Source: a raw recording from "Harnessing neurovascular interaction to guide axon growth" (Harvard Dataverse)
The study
The authors grow microvessels from human brain endothelial cells (hCMEC/D3, unlabelled) and GFP-labelled human brain pericytes in a collagen/hyaluronan hydrogel inside a microfluidic device, and test their barrier function. No neurons are described in this assay. Cell types and dye are inferred from the paper.

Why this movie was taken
It is one of several stage positions recorded in the barrier assay. 4-kDa FITC-dextran is perfused through the gel, outside the vessels; other recordings add thrombin, but they are not matched controls. File name: high-hyaluronan gel, static (read as grown without flow), no thrombin named; day 5 per the paper. One panel, one confocal plane, grey = 488 nm fluorescence: GFP and dextran share this channel, and anything the dye does not enter can look dark. 39 frames, 92.7 s apart, 0 to 58.7 min; 0.82 µm/pixel, field about 630 µm wide. Time 0 is frame 1; perfusion onset and pump rate are unrecorded. Images are smoothed and shrunk, with one fixed contrast (gamma 0.7), and not registered, so gel or focus drift can move cells or take them out of the plane. A field need not contain a lumen, and fields from one device may overlap.

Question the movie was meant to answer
How does fluorescence change over time in the gel and inside any cells or vessel lumens in the plane, and does the dye enter them?

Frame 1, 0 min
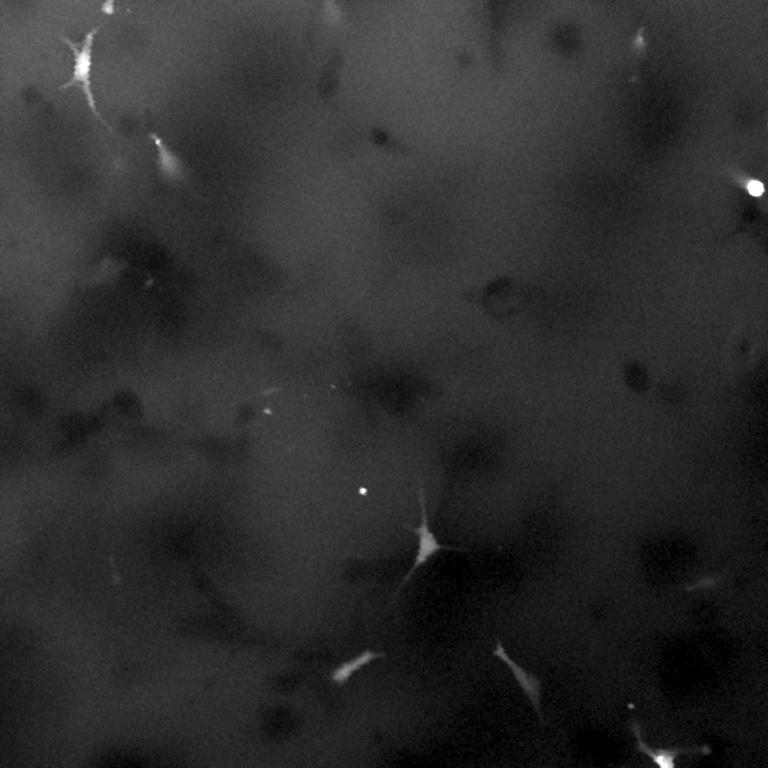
This gel holds two human brain cell types: unlabelled endothelial cells, which assemble into tubes and seal their borders with tight junctions, and GFP-expressing pericytes, which in brain capillaries wrap the endothelium and help keep it tight. The collagen/hyaluronan matrix around them is porous enough for 4-kDa dextran to diffuse through it. The dye is supplied from the gel side, so the test runs from tissue to lumen: intact membranes should exclude the dextran, and a sealed endothelium should slow its entry into any lumen, whereas leaky junctions would let the interior catch up with the gel.

At this first time point the pericytes are spread within the matrix, several sending out thin, tapering processes; the very bright round body near one edge may be a rounded or dying cell. The matrix already glows faintly, more toward the upper left than the lower right, so some dextran has probably arrived, although autofluorescence or uneven illumination could contribute. Small, sharp dark bodies, one with a dark rim around a greyer centre, are probably unlabelled cells excluding dye. The broader, blurred dark areas, including the chain in the close-up, could be out-of-plane cells, vessel segments or poorly filled gel. No lumen is certain yet.

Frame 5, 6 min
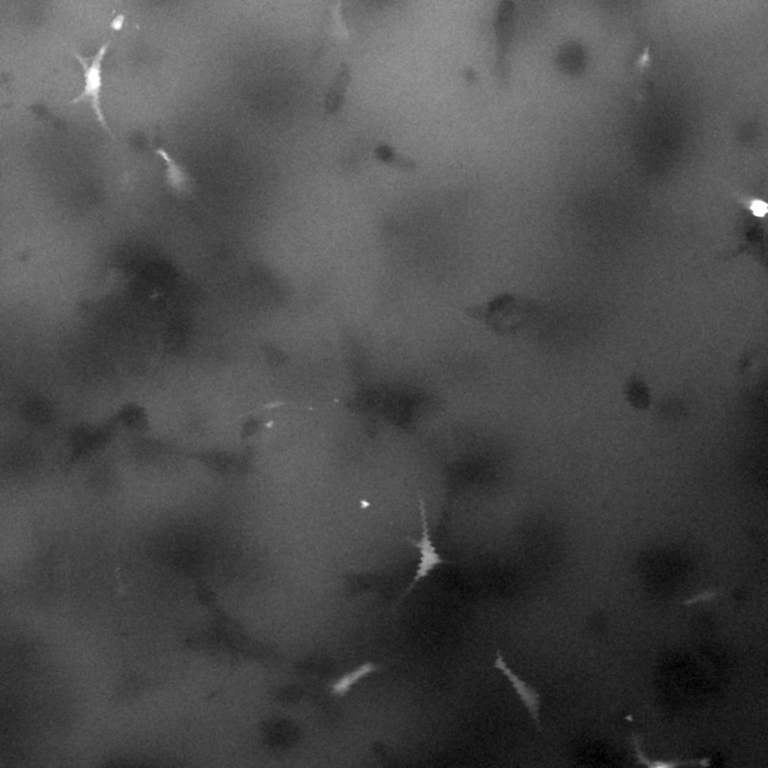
Dextran is now spreading into the gel: the matrix roughly doubles in signal and stays brightest toward the top and upper left, with the lower right lagging. That gradient supports the earlier guess that dye had begun to arrive from that side. For a 4-kDa dextran, which diffuses at about 150 µm²/s in water [PMC3821608], spread over a few hundred micrometres in six minutes is plausible, with flow through the gel possibly helping.

The sharp dark bodies brighten much less than the matrix and so stand out more clearly, as expected if intact cell membranes exclude the dye. The dark-rimmed body is different, because its grey centre rises roughly along with the gel. It could be a small dye-accessible space, a cell over- or underlain by bright gel, or an early lumen; one plane cannot separate these, so it does not yet show leakage.

The pericytes keep their shapes and are carried with the dark cells by roughly 10–18 µm, away from the dye-rich side. Cells nearer that side move farther, so the gel itself is being pushed along and compressed by about 1%, which stage drift alone could not do. Perfusion pressure is a likely cause, though its onset is unrecorded; the cells are not visibly migrating.

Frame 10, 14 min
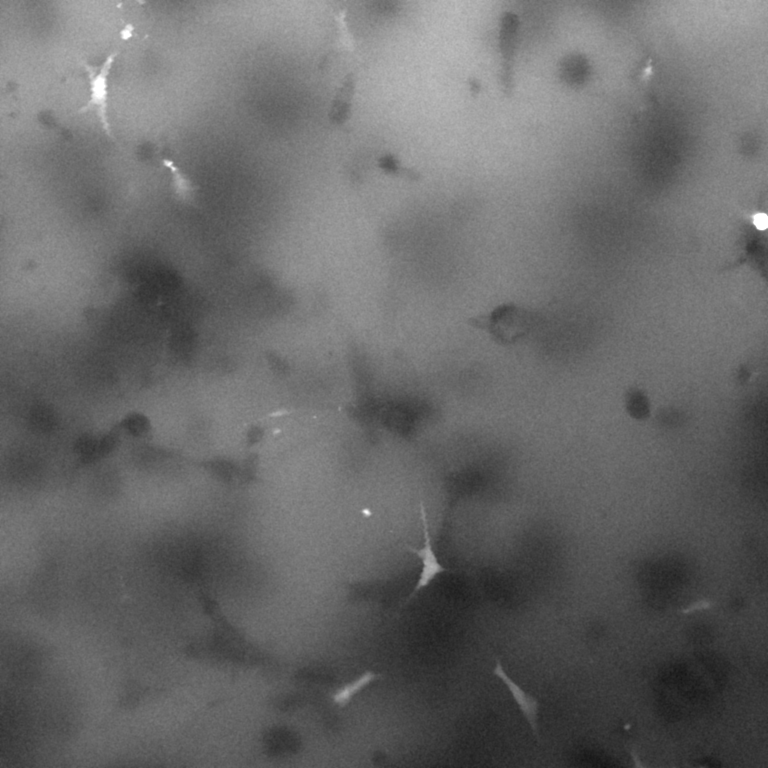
Dextran keeps accumulating in the gel without reaching a plateau. The matrix brightens steadily, and the upper right has nearly caught up with the upper left, so the gradient now runs mainly from top to bottom. The lower right still lags but is filling, which fits diffusion over hundreds of micrometres, perhaps aided by flow.

The broad, blurred dark areas brighten somewhat yet keep their outlines. Small dextran should even out gaps of 50–100 µm in open gel within minutes, so poorly filled gel now seems a weaker explanation than dye-excluding cells or vessel segments above or below the plane.

Sharp dark cells continue to exclude dye; one beside the very bright round body shows a tapering process in silhouette. The dark-rimmed body's interior still rises with the gel inside a persistent rim, but it remains unproven as a lumen. Pericytes hold their shapes while the gel carries them another 7–10 µm or so, more slowly than before and still with slight compression; one at the lower edge is carried mostly out of view.

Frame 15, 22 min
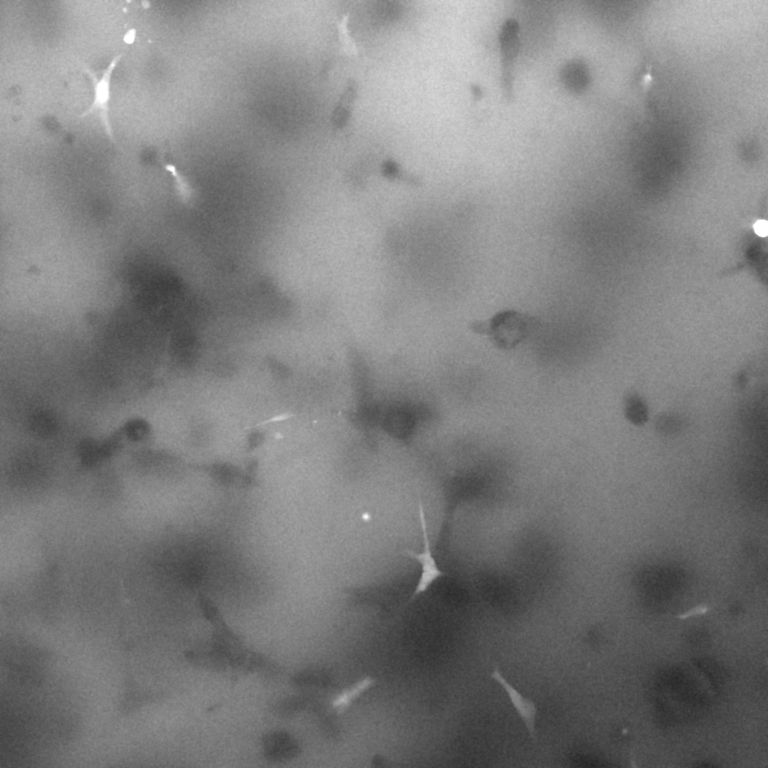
Dextran is still loading into the gel: the matrix brightens gradually across the whole field and the lower right keeps filling, but the top stays ahead, so the tissue side has not reached equilibrium. The broad dark areas also lighten but keep their shapes. Scattered light from dye in the surrounding gel could explain that without any dye crossing a membrane or endothelium.

The compact cells remain darker than the gel, consistent with intact membranes. The dark-rimmed body now shows a more complete rim around a mottled centre still roughly a quarter dimmer than the matrix, so its interior has kept pace with the gel without gaining on it. A small cell in the left-hand cluster has gained a paler centre. Because several pericyte processes sharpen or fade at the same time, a slight focal shift could account for both, so neither shows dye entry or a newly formed lumen.

Pericytes keep their branched or spindle shapes and move with their neighbours by only about 4–6 µm as the gel's compression tails off. The serrated pericyte edges, still strong at 17 min and gone by 19 min, are scan vibration, not membrane ruffling, because dark cells show the same zigzag.

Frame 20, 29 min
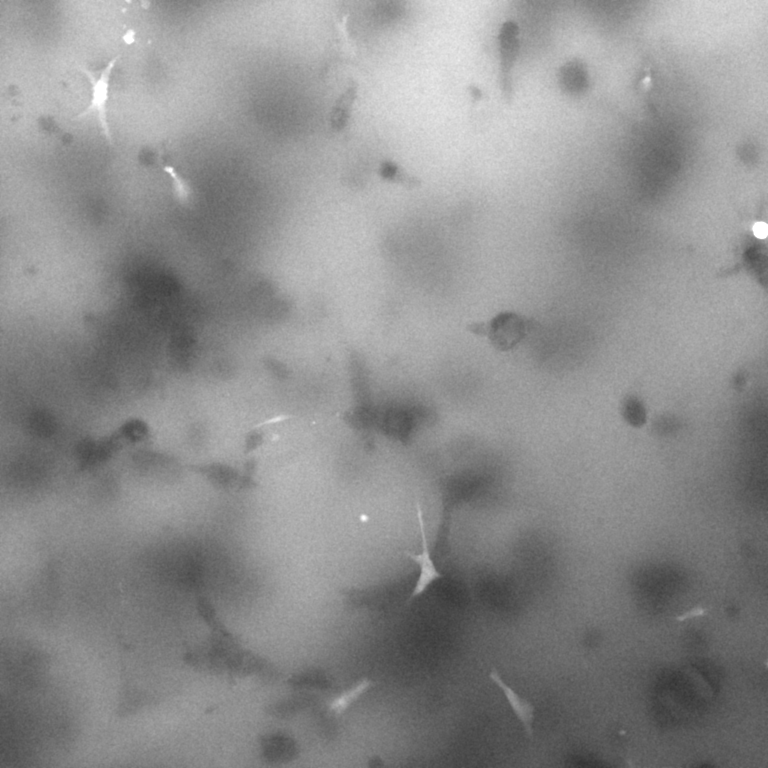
Dextran continues to load the gel, a little more slowly than before: the matrix gains nearly a fifth over these seven minutes and the lower right nearly a third. The top remains ahead and the lower right remains darkest, so the tissue side has still not equilibrated. The broad dark areas, including the large one on the left, lighten in step with their surroundings and keep their outlines. This again favours dye-excluding cells or vessel segments outside the plane, with scattered light adding some signal.

The dark-rimmed body now has a thinner rim and a mottled interior, clearly darker than the gel. Its interior is not steadily catching up with the matrix, which weakens the case for a filling lumen. Its short, tapering side process fits a single cell, probably cut at a slightly different depth. An elongated cell near the top gains a paler centre while the pericyte above it fades, so focus drift is a likely explanation there too.

Compact cells still exclude dye. Pericytes keep their shapes and shift with their neighbours by only about 2 µm, with no clear migration.

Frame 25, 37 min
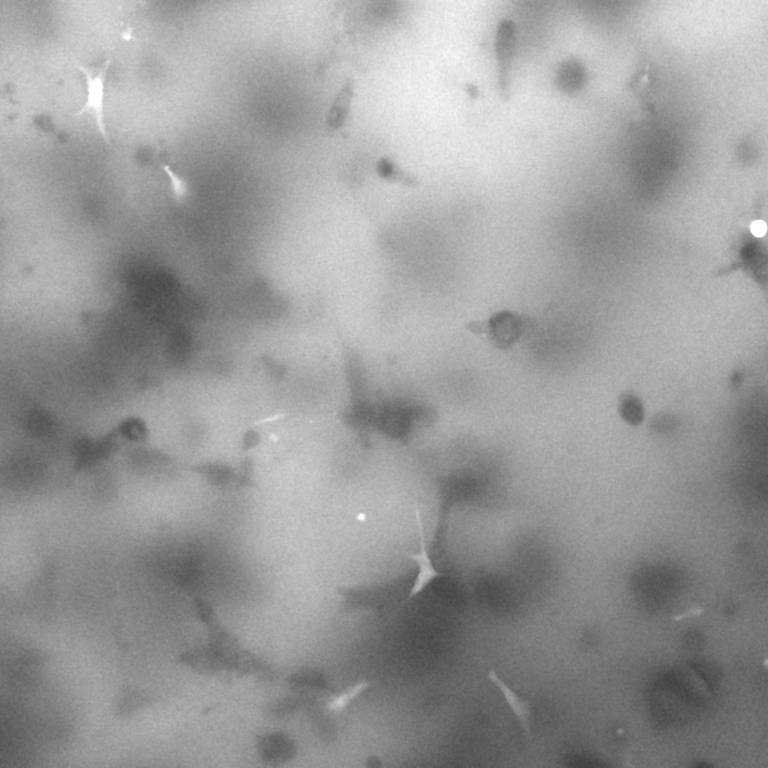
Dextran is still loading the gel at only a slightly lower rate: the matrix gains about an eighth, and the lower right, though still darkest, gains proportionally most. Supply from the upper side therefore still exceeds spread or loss farther down, although uneven illumination could contribute to the lasting gradient. The broad dark region on the left keeps its core and outline, and its interior stays at about half the gel signal, so it is not visibly equilibrating.

The dark-rimmed body again has a stronger rim and a mottled centre that stays below the matrix, further weakening the filling-lumen idea. A large rounded body near the lower right shows pale oblique bands between dark margins more crisply. These could be gel-filled clefts in a cell cluster or a small lumen, but they were already visible at 29 min, so no new dye entry is shown.

Bright specks beside the upper-left pericyte fade as its cell body looks fuller, pointing to focal drift. Pericytes and dark cells shift together by about 2–4 µm, now back toward the dye-rich side, as if the gel were starting to relax from its earlier compression; there is no clear migration.

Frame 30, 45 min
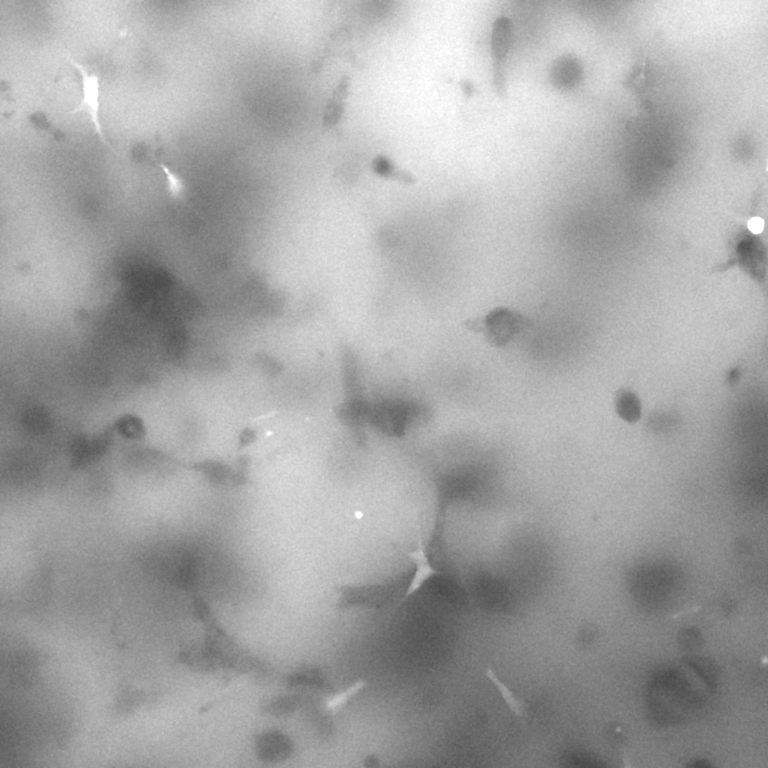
Dextran is still accumulating, with little loss of pace: the matrix gains about a tenth over these eight minutes and the lower right about a sixth. The top still leads, but its lead over the lower right is shrinking, so the gel is still filling and not yet at a steady state; uneven illumination could explain only part of the gradient. The broad dark region on the left keeps its core and outline, so it shows no visible catch-up with the gel.

The dark-rimmed body loses much of its distinct rim and becomes a more even grey, still darker than the matrix, with tapering extensions on both sides. This fits a spread cell sectioned at a changing depth better than a filling lumen. The long process of the lower-central pericyte and the thin pericyte at lower right fade over the same period, probably from focal drift rather than retraction. The banded body keeps its pale clefts without clear filling, and compact cells still exclude dye. Pericytes and dark cells shift together by about 3–4 µm as the gel continues to move back and expand slightly, so migration is not evident.

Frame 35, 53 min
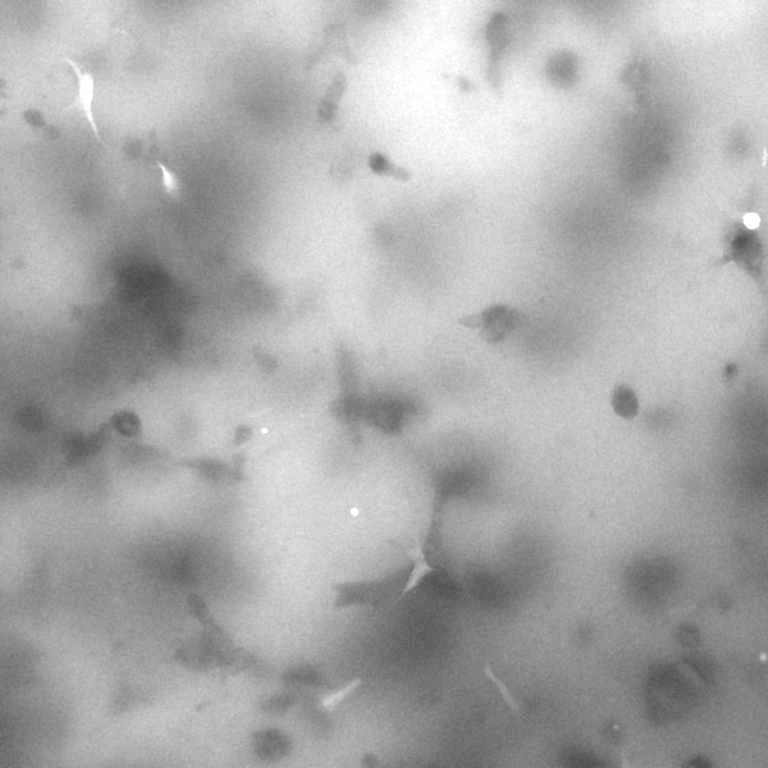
Dextran loading slows clearly: the matrix gains about 5% over these eight minutes, half the previous step, and the upper left is almost level. The lower right still rises by about a tenth, so the top's lead keeps shrinking. The dye is therefore still spreading down the field and has not reached a balance of supply and loss, although uneven illumination could add to the gradient. The broad dark region on the left keeps its core and outline, and its level relative to the gel does not rise.

The banded body near the lower right keeps one clear pale band, at about three quarters of the surrounding gel signal, while the fainter band stays indistinct. The clear band has not gained on the gel, so no filling lumen is shown and gel-filled clefts in a cell cluster remain more likely. The formerly dark-rimmed body remains mottled and darker than the gel, with its tapering extension still present, and the small ring-shaped cell on the left shows no clear gain at its centre.

Pericytes and dark cells shift together by about 3–5 µm, while fine GFP-bright strands fade, probably from focal drift rather than retraction.

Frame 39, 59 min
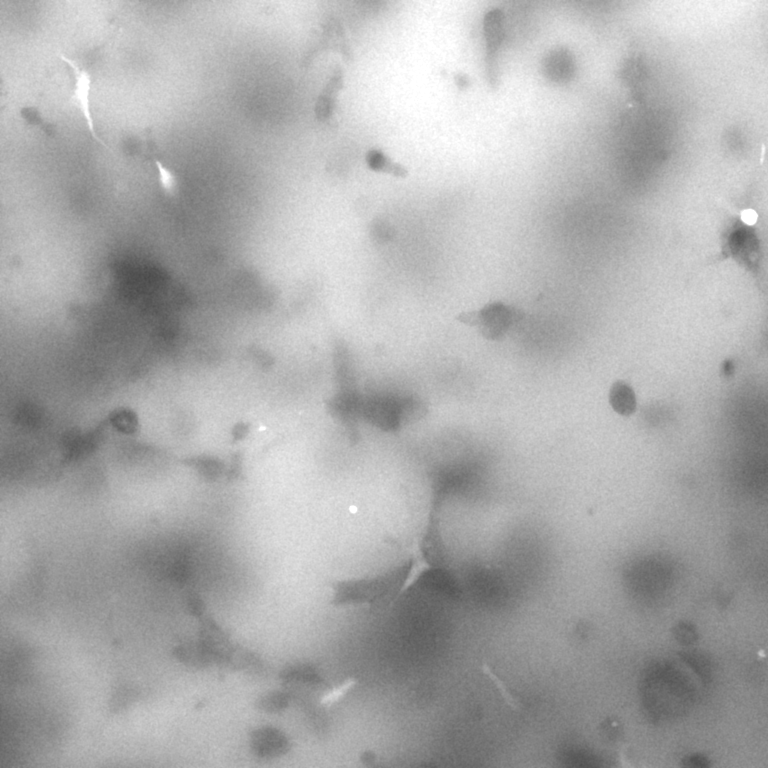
Dextran in the gel is now close to a plateau: the matrix gains only about 2% over these last six minutes. The lower right still gains about 4% and remains well below the top, so the field has slowed without becoming fully steady or evenly filled. Display saturation in the brightest gel near the top could hide a small rise there.

The broad dark region on the left keeps its core and outline. The compact cells remain darker than the gel after an hour of exposure, consistent with intact membranes excluding dextran. The formerly dark-rimmed body is a more even grey, still below the matrix. The dark cell beside the very bright round body now shows a paler patch inside a darker margin, but fine pericyte processes sharpen or fade at the same time, so a changed focal section is likelier than dye entry.

Pericytes and dark cells drift together by about 3–4 µm, without clear migration. Overall, the gel loads with dye, but with no confirmed lumen this field cannot test endothelial tightness.

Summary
This gel tests whether dye supplied from the tissue side crosses cell membranes or a vessel wall. A collagen/hyaluronan matrix lets 4-kDa dextran spread through it, intact cells should exclude the dye, and tight junctions should slow its entry into any lumen. GFP-labelled pericytes share the channel.

At 0 min the gel was faint. Dextran loaded fastest up to about 14 min, then at a slowly falling rate to 45 min, and levelled off only in the last minutes: the matrix gained about 10% from 37 to 45 min, 5% by 53 min and 2% by 59 min. The top led the lower right throughout, but its lead shrank from about sevenfold to about twofold, so the lower right was still catching up and no steady state is shown; uneven illumination or display saturation could contribute to what remains. Compact unlabelled cells stood out as dark shapes. Broad blurred dark regions lightened but kept their outlines, probably as cells or vessel segments outside the plane.

The gel itself moved. It was carried about 20 µm away from the dye-rich side and compressed by about 2% in the first 22 min, then partly moved back and re-expanded. An overlapping field of the same gel deformed in the same way, so perfusion pressure is a likely cause, though its onset is unrecorded. Pericytes rode with the gel and kept broadly similar shapes. Their fading processes, and the changing rims of nearby cells, coincided with probable focal drift, so neither retraction nor migration is shown.

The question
The movie answers the question partly. It shows clearly that fluorescence in the gel rises and then slows: compare 0, 14, 29, 45 and 59 min. It supports exclusion by compact cells, which remain darker than the gel at 59 min; one well-isolated cell stays at about half the gel signal from 22 min on. Light from dye above and below the plane prevents a measurement of what is inside them. It does not answer the lumen part. The best early candidate, the dark-rimmed body, had a centre at about three quarters of the gel signal until 22 min, which fell to about two thirds by 37–59 min as the rim became indistinct. A filling lumen should gain on the gel, so a cell cut at changing depth fits better. With no confirmed lumen, the field shows neither leakage nor an intact barrier.

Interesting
1. The lower-central pericyte lies against a dark band and a thin, curved dark strand, clearest at 45–59 min. It could be contacting an endothelial cord, an early step in vessel coverage. Confidence is low to moderate, because one plane can superimpose separate cells. A z-stack with CD31 and a basement-membrane stain would test it.

2. The small left-hand cell keeps a paler centre from about 22 to 59 min, within a chain of dark bodies. The centre stays well below the gel. It could hold a vacuole, since endothelial cells in collagen build lumens by fusing pinocytic vacuoles [PMC7307772], or dye taken up by pinocytosis. Confidence is low, since focus also changed. Dextran in a separate colour, a membrane label and z-stacks, with an uptake inhibitor, would separate these.

3. The very bright round body stays beside a dark cell with processes all hour. It may be a dying pericyte next to a neighbour that could engulf it. Their proximity is clear in this plane, but death and engulfment are guesses. Annexin V, a viability dye and longer 3D imaging would test them.

